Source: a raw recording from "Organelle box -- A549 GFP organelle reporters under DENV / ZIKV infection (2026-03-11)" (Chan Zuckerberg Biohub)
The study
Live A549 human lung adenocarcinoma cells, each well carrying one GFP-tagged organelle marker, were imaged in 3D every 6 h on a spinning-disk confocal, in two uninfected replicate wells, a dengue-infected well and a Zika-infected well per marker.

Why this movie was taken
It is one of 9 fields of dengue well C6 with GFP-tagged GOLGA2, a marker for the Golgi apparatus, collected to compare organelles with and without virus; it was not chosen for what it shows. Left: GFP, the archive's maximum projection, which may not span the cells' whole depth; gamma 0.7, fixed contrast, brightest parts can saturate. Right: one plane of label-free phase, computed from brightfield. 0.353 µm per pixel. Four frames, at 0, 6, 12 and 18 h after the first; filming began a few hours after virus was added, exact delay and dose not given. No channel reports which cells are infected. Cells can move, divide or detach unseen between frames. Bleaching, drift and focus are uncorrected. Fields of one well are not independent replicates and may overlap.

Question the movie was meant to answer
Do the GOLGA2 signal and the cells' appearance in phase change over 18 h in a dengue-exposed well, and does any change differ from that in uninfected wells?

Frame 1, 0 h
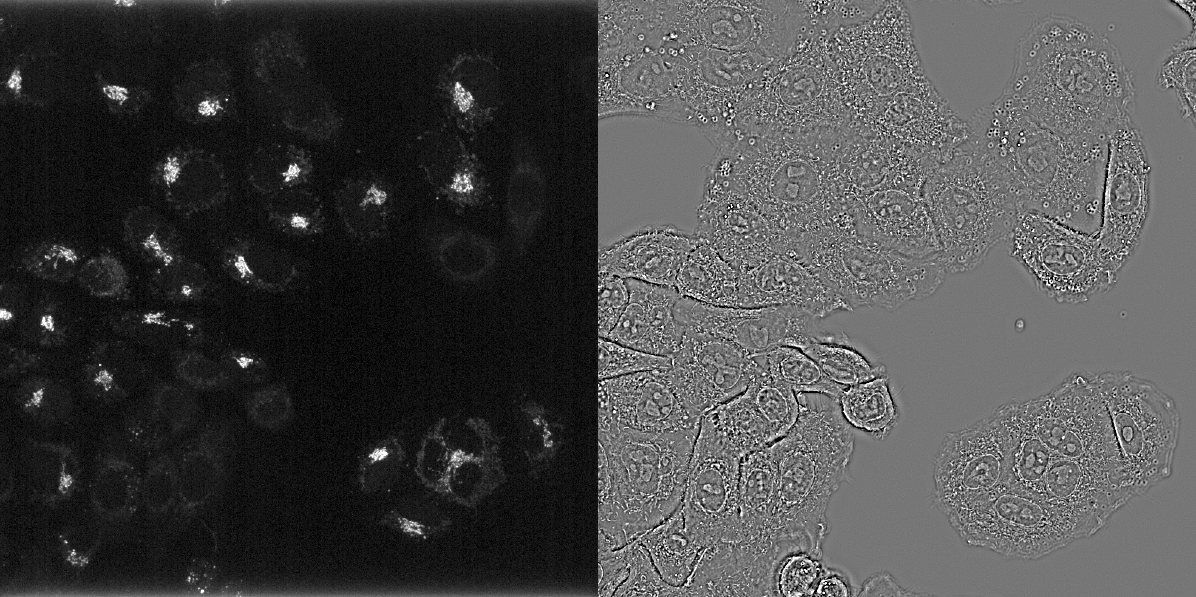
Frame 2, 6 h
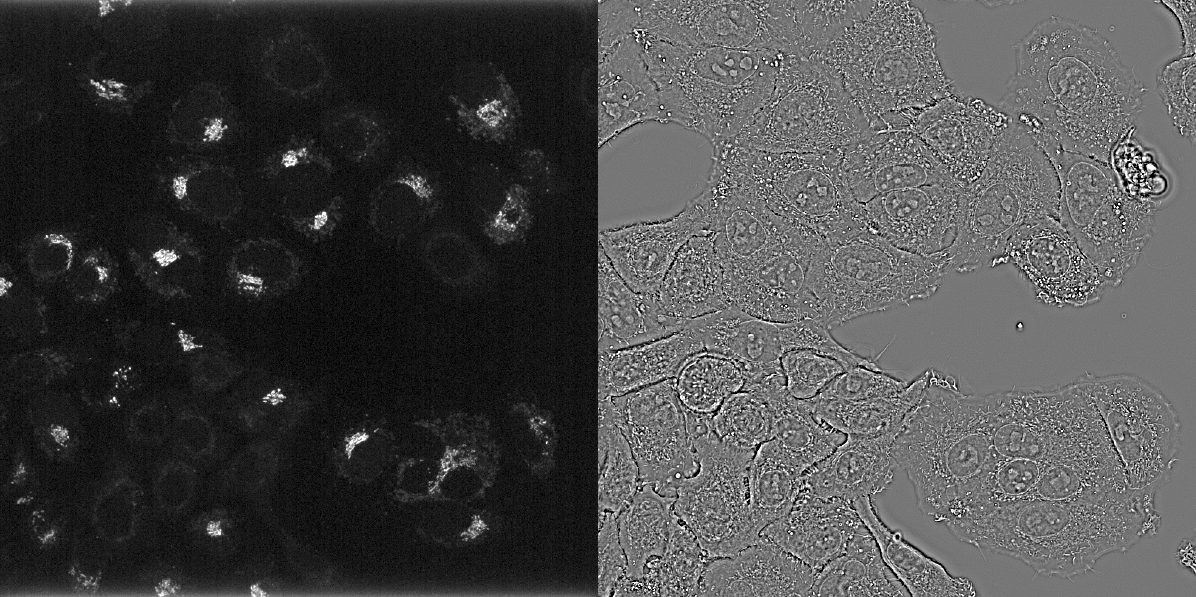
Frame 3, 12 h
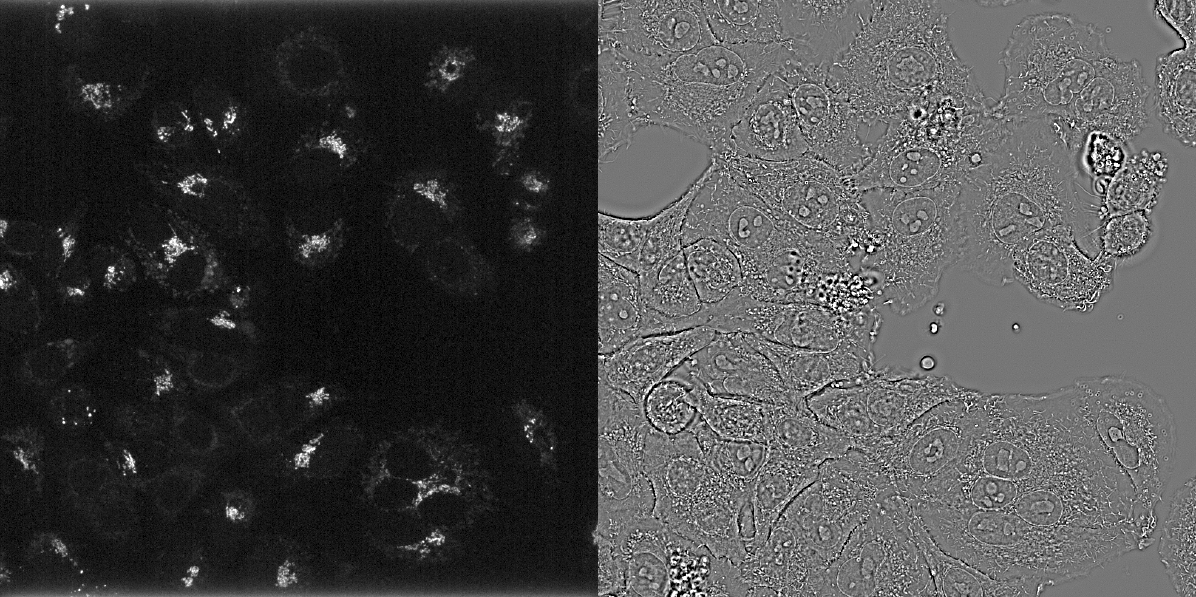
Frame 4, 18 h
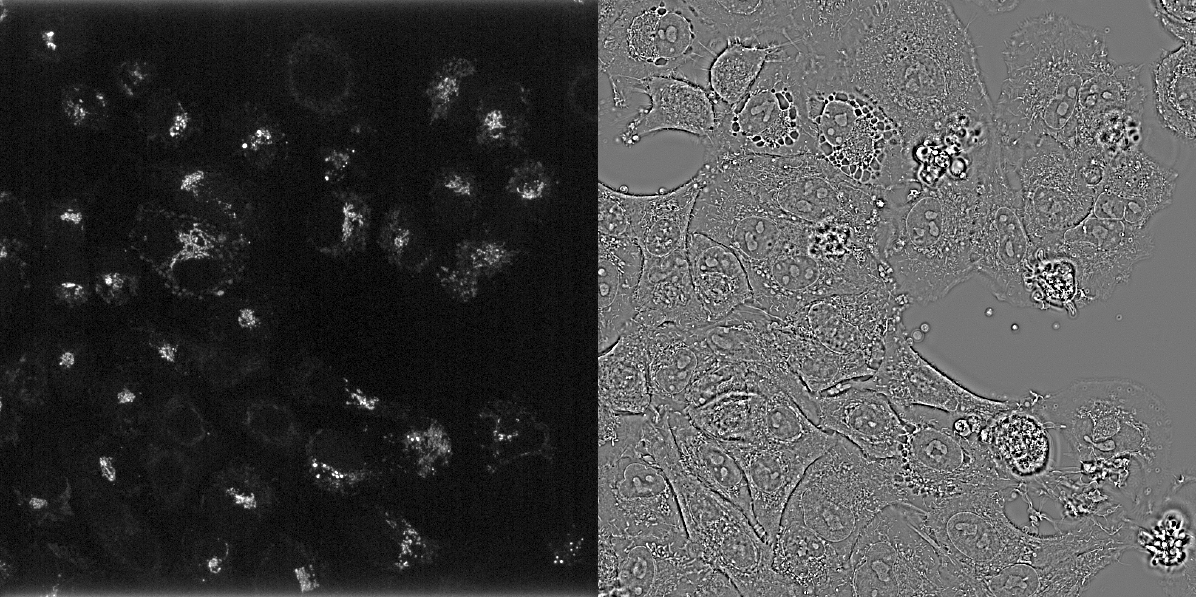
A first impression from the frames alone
Vacuoles line up around the nucleus, spare the cell periphery and exclude the cis-Golgi marker. At 18 h rounded vacuoles form a collar next to the nucleus, with coarse rings in the upper cells and a finer one in the lower cell. No such rings are seen at 12 h, so each arose within about 6 h. The notes report no comparable rings in the uninfected fields or in the second dengue field. The perinuclear placement suggests that ER near the nuclear envelope or centrosome-gathered endolysosomes swelled, and the two sizes could be stages of one process. ER-derived vacuolation is better known for Zika than dengue, so the compartment needs identifying. A paraptosis-like stress response without virus is also possible.

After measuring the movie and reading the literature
Fluid vacuoles ring nucleus and Golgi, dengue well
In the last frame of one dengue-exposed field, four lung cancer cells have a full or partial ring of dark, fluid-looking bubbles around the nucleus and its neighbouring Golgi; one more cell in another field of the same well has a weak version, and what causes it is untested.

Three things the claim needs could not be tested: whether these cells are infected, which compartment swelled, and whether another dengue well repeats it.

What is seen is narrower. At the last time point, four A549 cells of this field carry dark, thin-walled compartments around the nucleus. Two, B and C, are clear by every measure: 11 and 21 vacuoles at least 1.8 µm across, in 11 of 12 sectors. D has 8 and A has 4; uninfected comparison areas have 4 and 1. A therefore rests on its appearance and its largest vacuole. Nothing similar is visible at 12 h. Dark interiors, where nucleoli and granules are bright, and foam-like packing suggest fluid rather than lipid. That is inferred from one computed, edge-enhanced phase plane, which cannot show closure in depth.

The position needs restating. The ring encloses the nucleus together with the granular zone holding the Golgi, at the border with smooth outer cytoplasm. This weakens, without excluding, swelling of the nuclear envelope itself. In C and D some vacuoles reach cell borders. Bright Golgi pixels almost never fall in vacuoles (1 of 373 in A-C), but a rotation control is clear in only one of three cells, and GFP is a projection. Exclusion of the marker is not shown.

DENV_2 has one cell with a partial collar at 18 h, contrary to the first reader's note if that was the field meant. It is weak: its local density, 12 µm2, is below an uninfected area's 23 and debris at 29-33. DENV_5, two uninfected fields and one Zika field show none. The main field was chosen for the finding; without it, one positive of five fields lands among the two dengue fields by chance with probability 0.4. Whole-field dark-spot area also ends higher in every control. A dengue effect is a lead at about even odds; stress near dying and retracted neighbours remains a serious rival.

Vacuolation itself is known. The nearest opened paper reviews massive ER-derived vacuolation and paraptosis-like death in Zika infection; Zika-infected myoblasts and dengue-exposed monocytes also vacuolate, and A549 cells form macropinosome-derived vacuoles under a drug. What remains new is only the collar arrangement in a dengue-exposed epithelial line, provisional because the primary Zika paper could not be opened. ER and macropinosome or endolysosome origins are about equally plausible. LAMP1 wells of this experiment, more uninfected fields, ER and fluid-uptake markers and an infection stain would decide.

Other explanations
(a) Stress, light-dose or local dying-cell effect without virus, about 35%. For: two retracted cells and debris lie near A-C, a rounded dying cell lies beside D. Against: debris and rounded cells also occur in DENV_5 and ZIKV_7 without collars; two uninfected fields with the same frame spacing show none.
(b) Gaps between a retracting cell body and neighbours, about 10-15%. For: dark halos edge the retracted neighbours; some vacuoles of C and D lie on borders. Against: in B and the DENV_2 cell smooth cytoplasm continues outside the ring and vacuoles are individually walled.
(c) Lipid droplets or focus/reconstruction artefact, under 5% for B and C. The 0 h ring granules are small, round and peripheral; collar vacuoles are polygonal and packed while neighbours in the frame are in focus.
(d) Sampling chance: collars are rare, so two uninfected fields cannot exclude an equal rate. This stands.
(e) Coarse and fine collars as stages of one process: untested with 6 h sampling.

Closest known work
Nearest opened: PMC6971992 (passages opened), a review citing Monel et al. 2017: Zika induces massive ER-derived vacuolation and paraptosis-like death, by time-lapse and EM. Same: large vacuoles late in flavivirus infection. Left as new: only the arrangement (a collar around nucleus plus Golgi) in a dengue-exposed epithelial line, in five cells of unknown infection state. Monel itself (PMC5470047) was not in the open collection, so whether it shows dengue or a perinuclear layout is unchecked and novelty is provisional.
PMC7508361 (passages opened): Zika vacuolation of human myoblasts, paraptosis-like; virus and cell differ.
PMC8121593 (passages opened; abstract): dengue exposure vacuolates blood monocytes, correlated with TNF-alpha; ER origin only speculated. Same virus, blood cells.
PMC10754076 (passages opened): flaviviruses gather ER into perinuclear main replication compartments; no vacuole passage found with the search words.
PMC9640912 (passages opened): live DENV ER reporter, perinuclear ER signal rises over about 20 h; no vacuole collar in the passages returned.
PMC9267113 (passages opened): A549 vacuolation by macropinosome-derived methuosis after Jaspine B. Same cell line, no virus.
PMC3366941 (abstract only): early dengue ER rearrangement, confocal and DIC.

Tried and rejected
Whole-field dark-spot counts end higher at 18 h than at 0 h in every field opened, controls included, and pick up granular cytoplasm and debris, so they do not support a dengue effect alone. Sector occupancy alone is not specific (an uninfected nucleus scored 7/12). Total area per cell alone is not specific (58 µm2 in an uninfected granular area against 60 and 62 in D and B). Golgi exclusion by rotation was clear in only 1 of 3 cells. Tracking collared cells back to 12 h was not attempted: movement and division make identity unsafe.

